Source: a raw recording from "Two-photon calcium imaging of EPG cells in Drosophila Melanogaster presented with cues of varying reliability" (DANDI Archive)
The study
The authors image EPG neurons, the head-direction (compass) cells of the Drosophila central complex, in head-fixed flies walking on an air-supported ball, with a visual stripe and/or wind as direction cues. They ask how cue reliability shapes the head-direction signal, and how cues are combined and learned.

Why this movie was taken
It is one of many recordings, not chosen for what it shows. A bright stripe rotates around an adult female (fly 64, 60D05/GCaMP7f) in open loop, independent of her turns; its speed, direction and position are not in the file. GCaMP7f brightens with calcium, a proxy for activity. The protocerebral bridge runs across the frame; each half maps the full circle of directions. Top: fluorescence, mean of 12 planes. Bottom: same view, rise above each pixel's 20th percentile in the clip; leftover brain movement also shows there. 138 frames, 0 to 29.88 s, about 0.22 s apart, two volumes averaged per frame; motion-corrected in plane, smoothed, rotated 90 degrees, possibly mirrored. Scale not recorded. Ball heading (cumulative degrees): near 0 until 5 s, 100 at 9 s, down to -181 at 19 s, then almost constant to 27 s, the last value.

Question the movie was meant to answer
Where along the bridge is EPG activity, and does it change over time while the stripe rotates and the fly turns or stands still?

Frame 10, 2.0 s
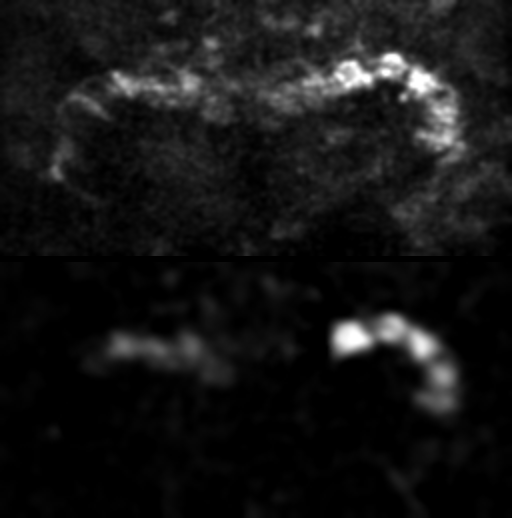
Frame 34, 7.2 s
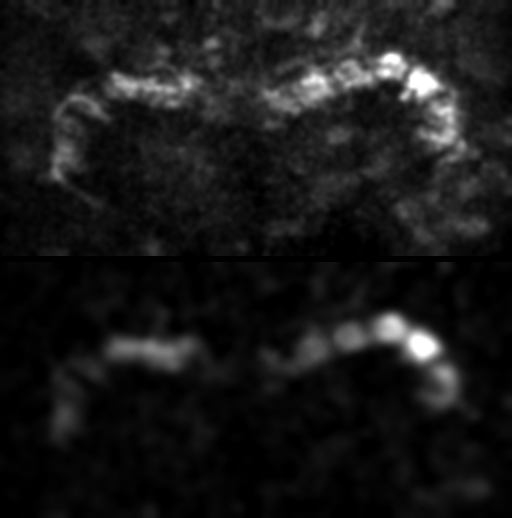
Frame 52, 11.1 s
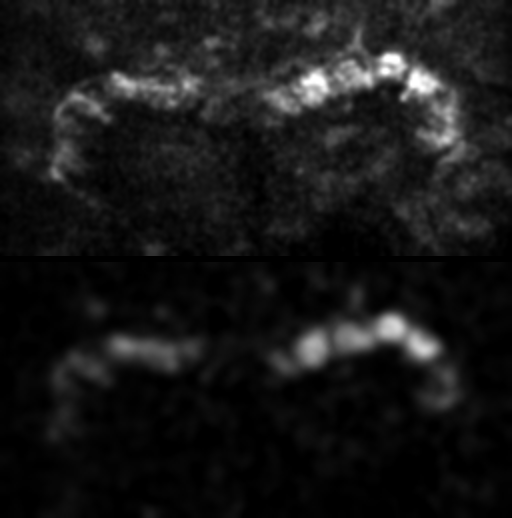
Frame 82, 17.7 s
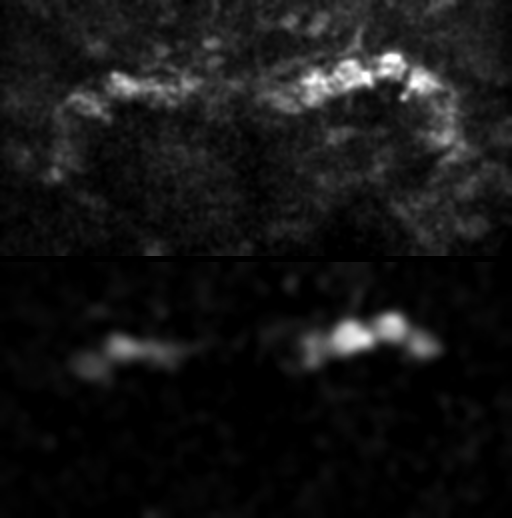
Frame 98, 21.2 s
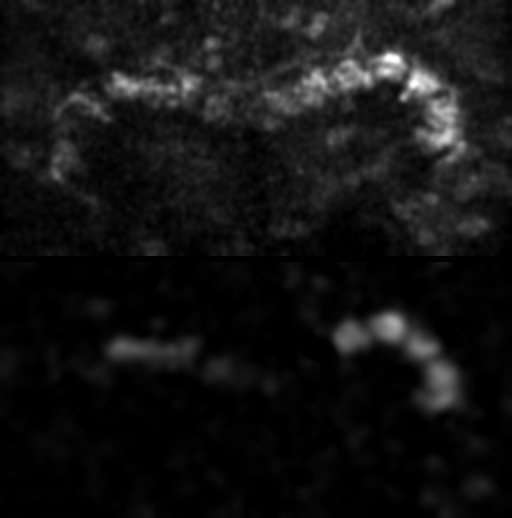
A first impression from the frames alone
One sector of the compass map drops out of both halves while the fly turns and returns when she is still. Seen: in the still periods (3.3, 5.0, 22.9, 24.6 s) the brighter half's outer end is a strong stop on each lap, and the other half's medial end lights with it. During turning (about 7.6-16 s) both sites stay near baseline, and activity passes from the medial pair almost directly to the third to fifth glomeruli, yet the lap time stays near 1.9 s. The earlier notes gave this only for the brighter half. The matching loss at the partner site, which lies at the opposite end of its own arm, makes simple drift of one arm out of focus less likely and suggests that EPG neurons for one range of directions are skipped. Inference: self-motion input, walking state or a shifted offset between map and stripe may deform the visual map, so the same stripe rotation is represented with unequal angular spacing in different states. The return at 22-25 s argues against irreversible learning or bleaching.

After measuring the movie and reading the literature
Active arc of fly compass shifts around turning
While a bright stripe circled one fly about every 1.9 seconds, one part of her compass nerve-cell map weakened during a bout of turning and recovered after it while a neighbouring part did the opposite; two other flies with a similarly fast cycle did not lose that part when they turned.

Tests that failed or could not be run come first. The turning effect did not repeat in any of four other clips. In the two with a similarly fast lap, the outer share of activity against turning had rho +0.43 (fly 68) and +0.02 (fly 63), 13 laps each. Stripe position, forward walking and single planes are missing, so cause and mechanism are untested.

In this one clip the reader's observation holds. A stripe circles about every 1.94 s. The two outermost glomeruli of the brighter half and the medial glomerulus of the other, which represent one range of directions, weaken during her single bout of turning and recover after it. The outermost site goes 2.27, 1.31, 1.00, 1.55 in mean dF/F across still, + turn, - turn and still; the partner 1.70, 0.67, 0.49, 1.11. They correlate at 0.95. Over 13 laps the outer share falls with turning (rho -0.82), also within the seven faster-turning laps (-0.86).

The reader missed that glomeruli 4-6 do the opposite (+0.82) and are the thin part of the map when she is still. So the covered arc shifts; one sector is not simply silenced. Nor is it shown to be skipped: phase winding is 1.0 in every window, and the outermost glomerulus keeps a lap rhythm of about its still size. Coverage is uneven in both states, with a 124-163 deg phase jump between the third and fourth glomeruli in 6 of 6 overlapping windows. Laps look more travelling when still (0.45-0.55) than turning (0.17-0.36).

Focus is not excluded. Trough brightness falls at these sites, the reader's own refutation line, and structures outside the bridge change in parallel. But those structures follow the bump in another clip, turning minima are not below the inactive level there, in-plane shift was 0.1 px or less, and neighbours gain as these lose. A plane-specific loss could hide in the 12-plane mean.

Turning is a possible cause only. The third shift begins at 26.6-27.2 s with the ball nearly still, and there are about three transitions. In fly 68 the same sector gains at turn onset, and in fly 63 the arc stays put. Drift or spontaneous switching is at least as likely.

The source Methods place this stimulus series in Extended Data Fig. 7, which I could not see. The nearest opened paper, PMC9729112, used a slow bar and links cue influence to dopamine and movement. Next: recover stripe position and forward speed, and compare still and turning laps at each speed across flies.

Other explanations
1. Offset drift or a spontaneous switch of the favoured arc that coincided with turning (0.40). For: about three transitions in one clip, the third beginning with the ball nearly still, no replication. Against: share graded with turn speed within the bout.
2. Focus shift (0.12). For: trough F at the sites falls while turning (R7 427 to 259, R8 475 to 261, L7 213 to 113), which is the reader's own refutation line, and a neurite (142 to 197), a soma (109 to 161) and the first component outside the bridge follow the same slow course; a streak at lower right has the opposite sign in part. Against: in-plane shift 0.1 px or less; turning minima (247/242) are not below the inactive level of the same glomeruli in the other clip of this fly (214/158), though that comparison crosses recordings; the neurite and soma follow R3 (0.63) and R4 (0.64) there, so they carry activity; R4-6 gain as R7-8 lose; the stack spans 12 slices at 5 um.
3. Turn velocity added to cue velocity (0.05). Against: same sector in both turn directions.
4. Bleaching (under 0.02). Against: recovery at 20.5 s.
5. Projection, averaging, excerpting. The 12-plane mean could hide a plane-specific loss (rival 2). Two-volume averaging (about 41 deg of stripe per frame) and the slow indicator can make a fast passage look like a gap, but apply equally to both states. The bottom panel's percentile baseline is not the source: the effect is in the upper panel. The 30 s clip limits the number of transitions and heading ends at 27 s.

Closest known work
Nearest opened: PMC9729112 (by passages). EPG imaging with an open-loop bar at about 18 deg/s. Same: the influence of a cue on the bump varies, dopamine paired with the cue strengthens it, bump amplitude rises with rotational speed. Differs: slow bar; no passage found on part of the ring losing activity with behavioural state. Left as new: at about 186 deg/s, in one clip, the covered arc shifted within about one or two laps of turn onset and after turning stopped.
PMC12321575 (by passages): same data; cue weights and mapping change over minutes.
PMC5440168 (by passages): P-EN neurons move the bump in turns; no fast open-loop stripe in the passages seen.
Not reached: PMC4704792 is not in the collection. Landmark-jump and remapping papers were not returned; that they report bump jumps and offset changes is from memory, a lead only.

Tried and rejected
- Non-bridge brightness as a focus index: not usable, those structures follow the bump in the second clip of this fly.
- Phase winding to show incomplete laps: it was 1.0 in all windows, so incomplete laps are not shown.
- Decoded position swinging between glomeruli 1.5 and 5 while turning: depends on normalisation borrowed from the other clip and cannot tell a swing from a jump; not relied on.
- Frame-wise circular shifts (0 of 103) and lap shifts (0 of 12): kept as description only, since there are about three state changes.
- Turn velocity addition: rejected, both directions lose the same sector.

